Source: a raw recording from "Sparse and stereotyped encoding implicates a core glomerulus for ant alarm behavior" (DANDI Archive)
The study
The authors image odour-evoked calcium in the antennal lobe, the brain's first smell centre, of living clonal raider ants (Ooceraea biroi). They ask how alarm pheromones are represented across glomeruli and how alike this is between individuals.

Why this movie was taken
It is one of many recordings in which ants received an alarm pheromone, a general odorant or paraffin oil (negative control); this ant belongs to the unilateral alarm pheromone set. It was not chosen for what it shows and may be uneventful. A worker 92-99 days into adulthood received 12% 4-methyl-3-heptanol, an alarm pheromone, from 2.3 to 7.3 s. Olfactory sensory neurons express GCaMP6s (ObirOrco-QF2, 15xQUAS-GCaMP6s), brighter when calcium rises. Right antennal lobe; up is lateral, right anterior, though the picture may be rotated or mirrored. Left: fluorescence, dim planes brightened. Right: largest dF/F among planes against the first two volumes, black 0% or less to white +150%; falls are not shown. Two-photon maximum projection of 8 of 33 planes, 35-140 µm deep, so depth is lost; 40 volumes, about 1.2 s apart, 0-47.18 s; 0.385 µm per pixel. Sideways shifts were corrected per plane; depth drift and bleaching were not. Movement or drift can cause speckle, patches or bright edges at right.

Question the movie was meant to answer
Does calcium change in the antennal lobe around the odour stimulus, and if so where, when and for how long?

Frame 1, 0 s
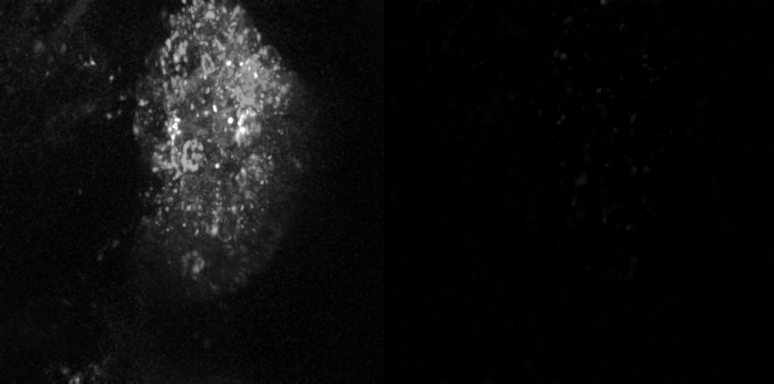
The olfactory sensory neurons of this ant send axons from the antenna into the antennal lobe, where axons carrying the same odorant receptor generally converge on one glomerulus. There they release transmitter onto projection neurons and local interneurons, which are unlabelled here. Clonal raider ants have roughly 500 glomeruli, so an odour can be encoded by which of them become active. When the pheromone binds receptors that work with Orco, the neurons fire, and calcium enters their terminals through voltage-gated channels. GCaMP6s reports that entry, so the movie follows the input to the lobe rather than its output.

The experiment is about to ask which terminals 4-methyl-3-heptanol recruits, and for how long. At 0 s no odour has been delivered and the terminals are at rest. Their resting fluorescence outlines a lobe packed with puncta and curled or ring-like profiles, probably axon terminals lining individual glomeruli, and it is weaker toward the presumed medial end. Brightness here reflects expression, terminal density and depth as well as calcium, so a bright glomerulus is not necessarily an active one. The dF/F map is almost empty, as expected for a volume that is itself part of the baseline; its faint specks are probably noise or slight movement.

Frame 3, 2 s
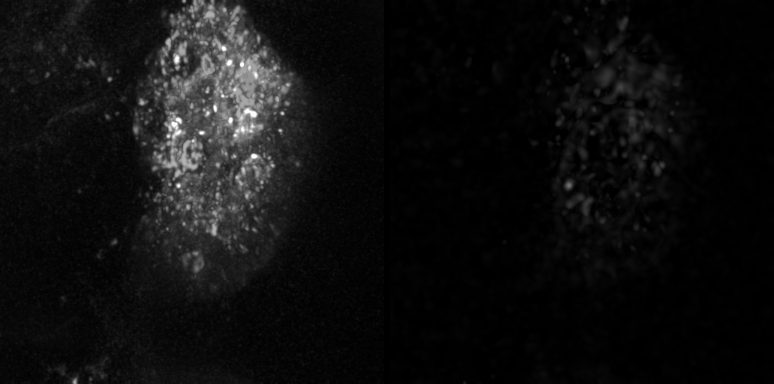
The lobe is at the very onset of the stimulus, and no glomerulus yet shows a convincing odour response. Counting volumes puts this one at about 2.4 s, just after the pheromone's nominal start at 2.3 s, so any odour has had little time to reach the antenna and drive calcium into the terminals.

The dF/F map has gained weak signal scattered over most of the lobe, with diffuse patches in the presumed lateral-anterior part and a few brighter spots near the posterior edge. Some could be the first calcium entry or spontaneous firing. However, the resting anatomy changed too: curled terminal profiles altered their outline and different puncta became bright. This points to the brain moving slightly in depth, which would produce such widespread speckle. This is also the first volume outside the baseline, so more noise is expected. A real response should strengthen within fixed glomeruli over the next volumes.

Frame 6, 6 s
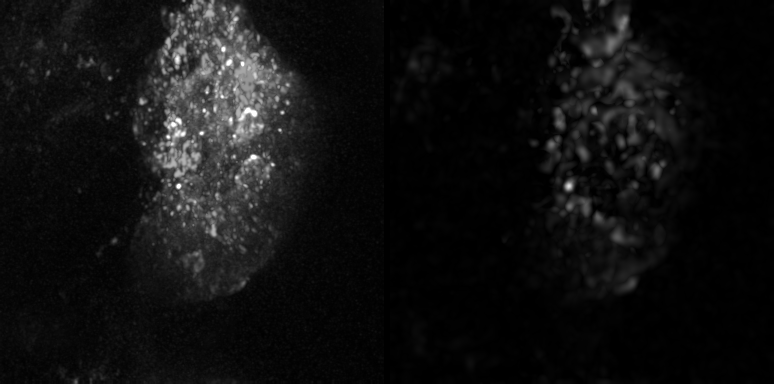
The pheromone is nominally present throughout this interval, but the lobe shows no clear set of glomeruli switching on. GCaMP6s signal does climb from 2 to 6 s, yet modestly and nearly everywhere, including thin arcs, the medial rim of the lobe and faint tissue posterior to it. Meanwhile the curled terminal profiles on the posterior side lose their outline and the medial border becomes more distinct. New tissue sliding into the imaged planes as the brain shifts in depth probably explains most of this.

Three places could still hold real calcium entry. At the lobe's medial tip, terminals in a thin strip along the rim brighten at 4 s, fade at 5 s and return more strongly at 6 s, by about 40% at their brightest. They brighten while odour is nominally present, but such flicker could equally come from tissue moving in and out of the planes. A broader lateral patch appears by 4 s and is stronger at 6 s, in step with the general speckle. A compact posterior spot also strengthens, but it was visible at 2 s, when odour had barely begun, and it matches a punctum that sharpens in the fluorescence, so drift is its likelier cause. If receptor neurons are responding, these signals should fall after the odour ends at 7.3 s; drift could leave them elevated.

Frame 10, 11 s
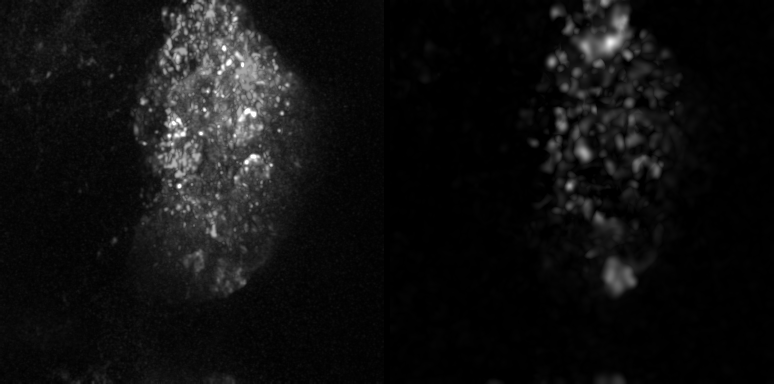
One glomerulus-sized cluster of terminals at the medial tip of the lobe, about 12 µm across, has now probably taken in calcium, the first convincing candidate for an odour response. Its signal is barely detectable at 7 s, about 4% above baseline, reaches about 30% by 8 s as a compact, lobed patch and stays in place, rising slightly to 11 s, while granular terminals there also brighten in the fluorescence.

Movement explains this poorly. At 8 s the lobe-wide speckle falls and the lobe returns close to its starting view, with the small curled terminal profile beside the patch almost as it was at 0-2 s; yet those earlier volumes show no patch. The speckle is back by 10 s while the patch hardly changes. A fainter patch beyond the medial border, at the field's edge, also appears by 8 s; it may be the matching glomerulus of the other lobe.

The onset falls around the nominal odour end, so late arrival of the pheromone or a slowly building response is plausible, and an off response less likely. A small tilt confined to the medial tip is not excluded.

The lateral patch rises and falls with the speckle, and the posterior spot merely persists before dimming at 11 s, which weakens both earlier candidates.

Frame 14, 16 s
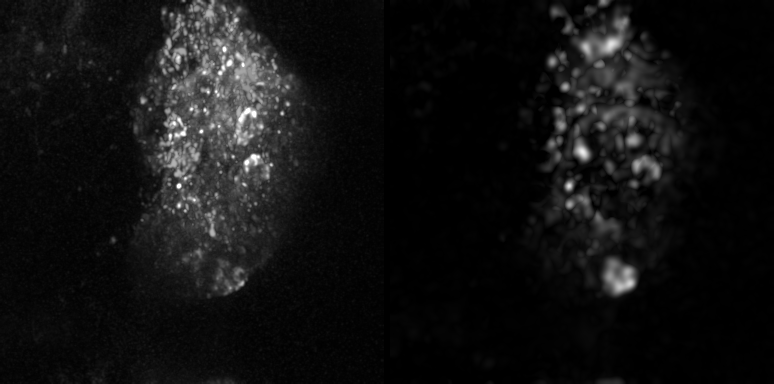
The medial glomerulus is probably still receiving calcium well after the odour's nominal end at 7.3 s, and in pulses rather than as one decaying response. Its terminals brighten sharply at 12 s, fade through 13 s to a low at 15 s, then rise again at 16 s, all within the same lobed outline. GCaMP6s typically decays over a second or so, so the fall fits calcium clearance, while the rebound suggests renewed receptor-neuron firing. Lingering pheromone or bursting activity could drive this; without a longer pre-odour record, spontaneous firing is not excluded. The faint patch beyond the medial border brightens with it at 12 s and then fades to about half by 16 s, with no clear rebound.

The rest of the lobe behaves differently: the posterior spot, a curled terminal profile and a broad arc strengthen gradually, while curled profiles sharpen in the fluorescence. Slow depth drift probably explains these. It does not readily explain the medial pulses, though small axial jitter could contribute. The posterior spot's earlier dimming was only temporary.

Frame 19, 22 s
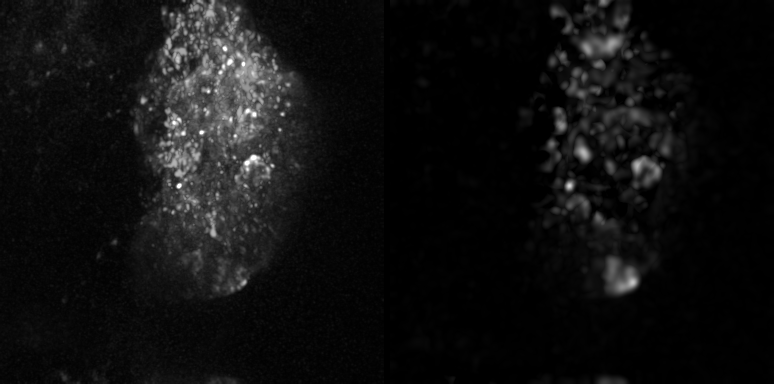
The medial glomerulus loses calcium signal again and then appears to regain it, but the second rise is less trustworthy as renewed firing. Its terminals fade from 16 s to a low at 18-19 s, still within the same lobed outline. The rest of the lobe keeps nearly the same view during this fade, so it fits calcium clearing as receptor neurons fire less. At 21-22 s the patch brightens as a wedge weighted toward the lobe's medial rim, and the granular terminals there give way to streaks and a bright edge. A neighbouring glomerulus could be active, or different tissue may have entered the imaged planes.

A depth shift near 22 s is supported elsewhere: one curled terminal profile loses its outline while its neighbour becomes a fuller ring. A larger spot among the curled terminals on the posterior side and the lateral patch both drop by about half after growing until 21 s, whereas the small posterior spot holds steady. The rise at 22 s may therefore owe much to axial movement. The patch beyond the medial border brightens again with it, so shared activity remains possible, though drift could also produce it.

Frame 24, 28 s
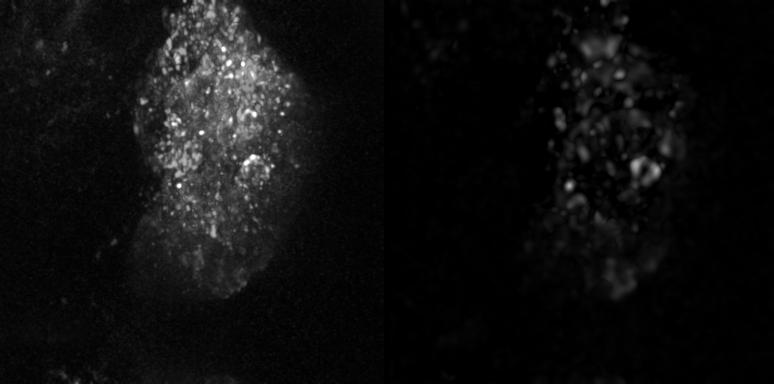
The medial glomerulus has largely lost its raised calcium signal by 28 s, about 20 s after the pheromone's nominal end, but it falls unevenly. Its terminals dim from 22 to 24 s, brighten at 25 s along the lobe's medial rim, then stay low at 27 and 28 s. The lateral patch and the larger spot among the curled terminals follow another pattern, strongest at 23 s, weaker at 24-25 s and partly recovered at 27 s, while the small posterior spot dips only at 24 s. That mismatch slightly favours separate bursts of receptor-neuron firing, although the rim edge returning at 25 s could be the same tissue moving back into the imaged planes.

The patch beyond the medial border dims to a trace at 24 s and returns only faintly at 25 s, so it still follows the medial glomerulus but at much lower strength. This is compatible with a matching glomerulus in the other lobe. Faint tissue posterior to the lobe appears at 24 s, so a depth shift probably contributes. The nearly constant ring-like terminal profile likewise fits lasting displacement better than an odour response.

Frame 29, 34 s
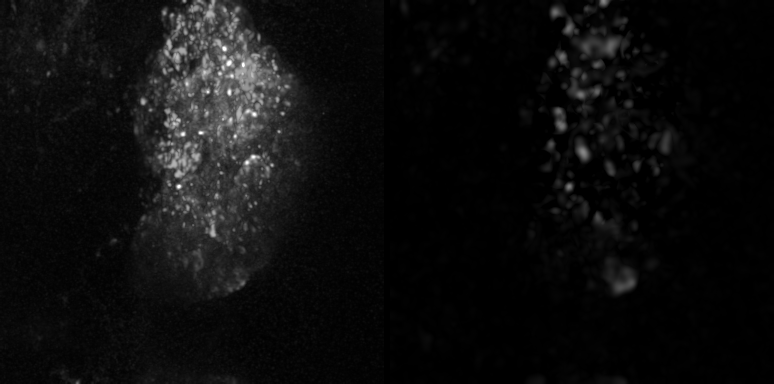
The lobe's clearest change here is probably mechanical: the brain shifts in depth again between 31 and 33 s, bringing different terminals into the imaged planes. The ring-like terminal profile in the presumed anterior half loses about half its signal at 30 s but keeps its outline to 31 s, then breaks into weak fragments as it opens into a curl. The broad arc, already fainter from 30 s, disappears with it, while the larger spot among the curled terminals, now elongated, and scattered puncta toward the lateral end strengthen. Such simultaneous exchange, without a new stimulus, fits displacement better than glomeruli switching on and off. It also shows that the displacement I called lasting at 28 s was partly reversible.

The medial glomerulus regains modest signal, becoming compact by 31 s and staying raised at 33-34 s. Because this begins before the ring breaks up, renewed calcium entry remains possible. However, the bright medial rim resembles the 22 s view, so returning tissue could explain it. Coming more than 20 s after the nominal odour end, this rise is weak evidence for a pheromone response; spontaneous firing would be equally plausible.

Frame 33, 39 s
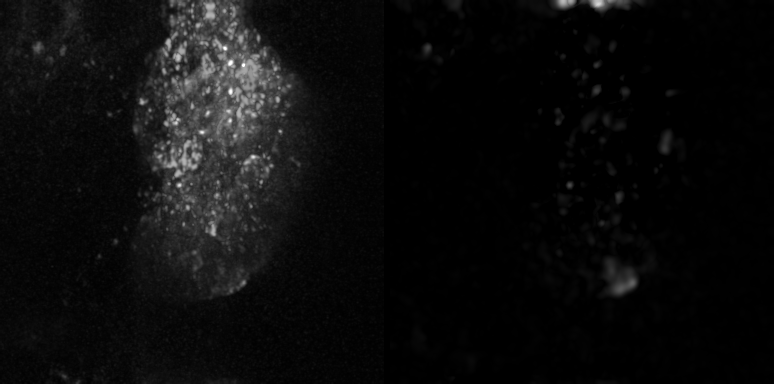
The medial glomerulus probably loses and regains calcium again, and here movement accounts less well for the fall. Its terminals hold or slightly gain signal to 35 s, then drop to a faint haze at 36-38 s, and the bright medial rim dims with them. The faint patch beyond the medial border falls at the same time. Meanwhile the opened curl and the elongated spot barely change and the lateral patch strengthens slightly, so a shift of the whole lobe is unlikely, although a local tilt remains possible.

Between 38 and 39 s the brain does move: most speckle and the lateral patch collapse together as the tissue also slides sideways by about 4 µm. The narrow neck and bright band that now appear at the lateral end come from correcting that slide, not from the lobe. The low speckle suggests much of the lobe has moved closer to its baseline depth. The medial patch nevertheless returns, to about a third of its 12 s strength, which favours real calcium entry. The patch beyond the border does not return with it. About 30 s after the nominal odour end, these pulses fit spontaneous bursting or lingering pheromone equally well.

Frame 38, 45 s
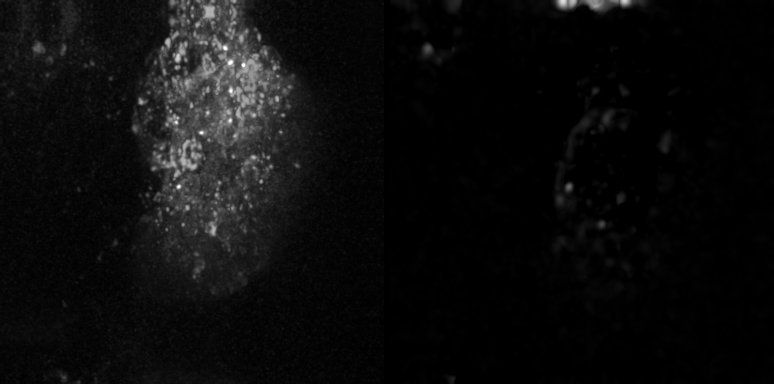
The medial glomerulus probably loses its raised calcium again. Its terminals are bright at 39 and 40 s, almost dark at 41 s and still low at 45 s, apart from a faint haze near the rim at 44 s. Such a drop within one volume is abrupt for GCaMP6s clearance, and a different cluster of terminals appears at the medial end at 41 s, so local displacement may have sharpened it.

Elsewhere the lobe appears to rock between depths. A pair of posterior puncta visible at 39 s returns at 42 and 44 s, whereas the smooth posterior arc dominates at 40, 41 and 45 s. The medial patch does not follow this alternation: it is bright in both views early and low in both later. This supports a real fall in receptor-neuron activity, although tilt of the medial end remains possible. The posterior spot, strongest with the arc at 41 s, is better explained by movement.

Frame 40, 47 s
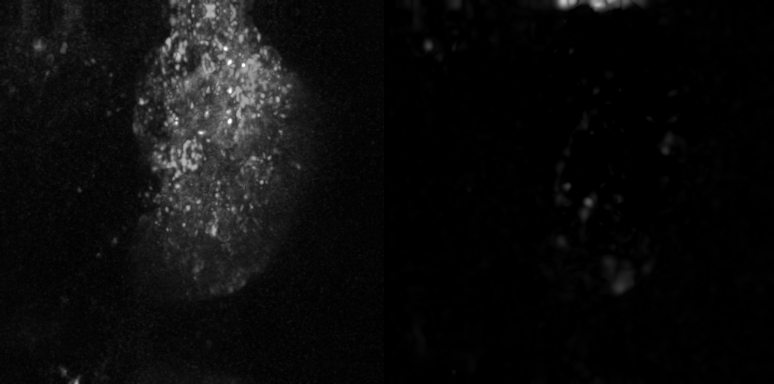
The medial glomerulus probably takes in calcium once more as the recording ends, about 39 s after the pheromone's nominal offset. Its terminals are almost dark at 45 s, rise within one volume to the familiar lobed patch at 46 s and hold at 47 s, while granular terminals at the medial tip also brighten in the fluorescence.

The brain moves at the same moment: the smooth posterior arc breaks into fragments and puncta just inside it strengthen. Depth or tilt may therefore contribute, although earlier the patch was low when similar puncta were in view, so that view alone does not bring it back. The rise is weak, about 10% on average, against about 70% at 12 s.

Overall, this glomerulus is the best candidate for real activity, first clear at 8 s and recurring in irregular, mostly weakening pulses. A strong rise just after the odour followed by weaker ones fits a pheromone response that outlasts the stimulus, but one recording with a pre-odour period of about 2 s cannot exclude spontaneous bursting. Most other changes fit movement better, and a weak response hidden beneath it cannot be excluded.

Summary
Olfactory sensory neurons carry odour signals from the antenna to glomeruli in the antennal lobe, where calcium entry through voltage-gated channels triggers transmitter release. GCaMP6s reports this input, not the output of projection neurons. Around the 4-methyl-3-heptanol pulse (2.3-7.3 s), weak signal rose across the lobe, but its speckle and changing terminal profiles point mainly to brain movement. One glomerulus about 12 µm across, at the presumed medial tip, became clear at 8 s, after a flickering strip along its rim at 4-6 s. It peaked near 12 s at about 70% on average, then rose and fell irregularly, with lows around 15, 18-19, 24, 27-30, 36-38 and 41-45 s and a weak return at 46-47 s. Most other signals followed shifts in depth and collapsed at 39 s as much of the lobe neared its starting view. The medial end did not fully return: a small curled terminal profile there is dimmer at 39 and 47 s than at 0 s.

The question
Yes, probably, in one medial glomerulus: its calcium is near baseline at 0-2 s and 7 s, clearly raised from 8 s, at or just after the odour's nominal end, and fluctuates with declining strength until 47 s. Movement explains the onset poorly, because at 8 s the neighbouring terminals look almost as they did at 0-2 s. Several later falls also happen while the lobe's view hardly changes. A link to the pheromone is likely but not proven. In a second trial of the same odour in this ant, a similar medial glomerulus rises at 7-8 s, peaks at 12-16 s and fluctuates for tens of seconds. With paraffin oil alone, the medial end only flickers near 4 s and shows no sustained rise. That control is imperfect, since the medial end looks different there and dims overall. Long persistence does not by itself argue for spontaneous firing: in another ant, responses to 3-hexanone also long outlast the pulse. A sparse response fits published work, in which few glomeruli respond to alarm pheromones (PMC11265976); whether this is one of the named alarm glomeruli cannot be told here. No other glomerulus within the lobe responds convincingly, but movement, maximum projection and hidden decreases could conceal responses.

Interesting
1. The medial glomerulus rises repeatedly, with peaks roughly 4-10 s apart. Its receptor neurons may fire in bursts as the response declines, or slow body movements may tilt it. Confidence in a real calcium rise is fairly high; confidence in each separate pulse is moderate at 12-19 s and low later. A calcium-insensitive red marker in the same neurons, a longer pre-odour recording and more odour and paraffin-oil trials would separate these.

2. A faint patch beyond the medial border arose with the medial one at about 8 s, peaked with it at 12 s, brightened again at 22 s and faintly at 25 s, and fell with it at 36 s. No other part of the field follows the medial glomerulus so closely, so it might be the matching glomerulus in the other lobe. Confidence is low to moderate, because it lies at the field's edge and did not return at 39-40 s. Imaging both lobes together, with each antenna stimulated separately, would test this.

3. Brain displacement began near odour onset and continued long afterwards. It was similarly large in this ant's second pheromone trial and smaller with paraffin oil, so it could accompany an attempted alarm movement, or be gut or muscle activity unrelated to odour. Movement is likely; with so few trials an odour link is speculative. Filming legs and antennae while tracking depth, across pheromone and control trials, would test it.

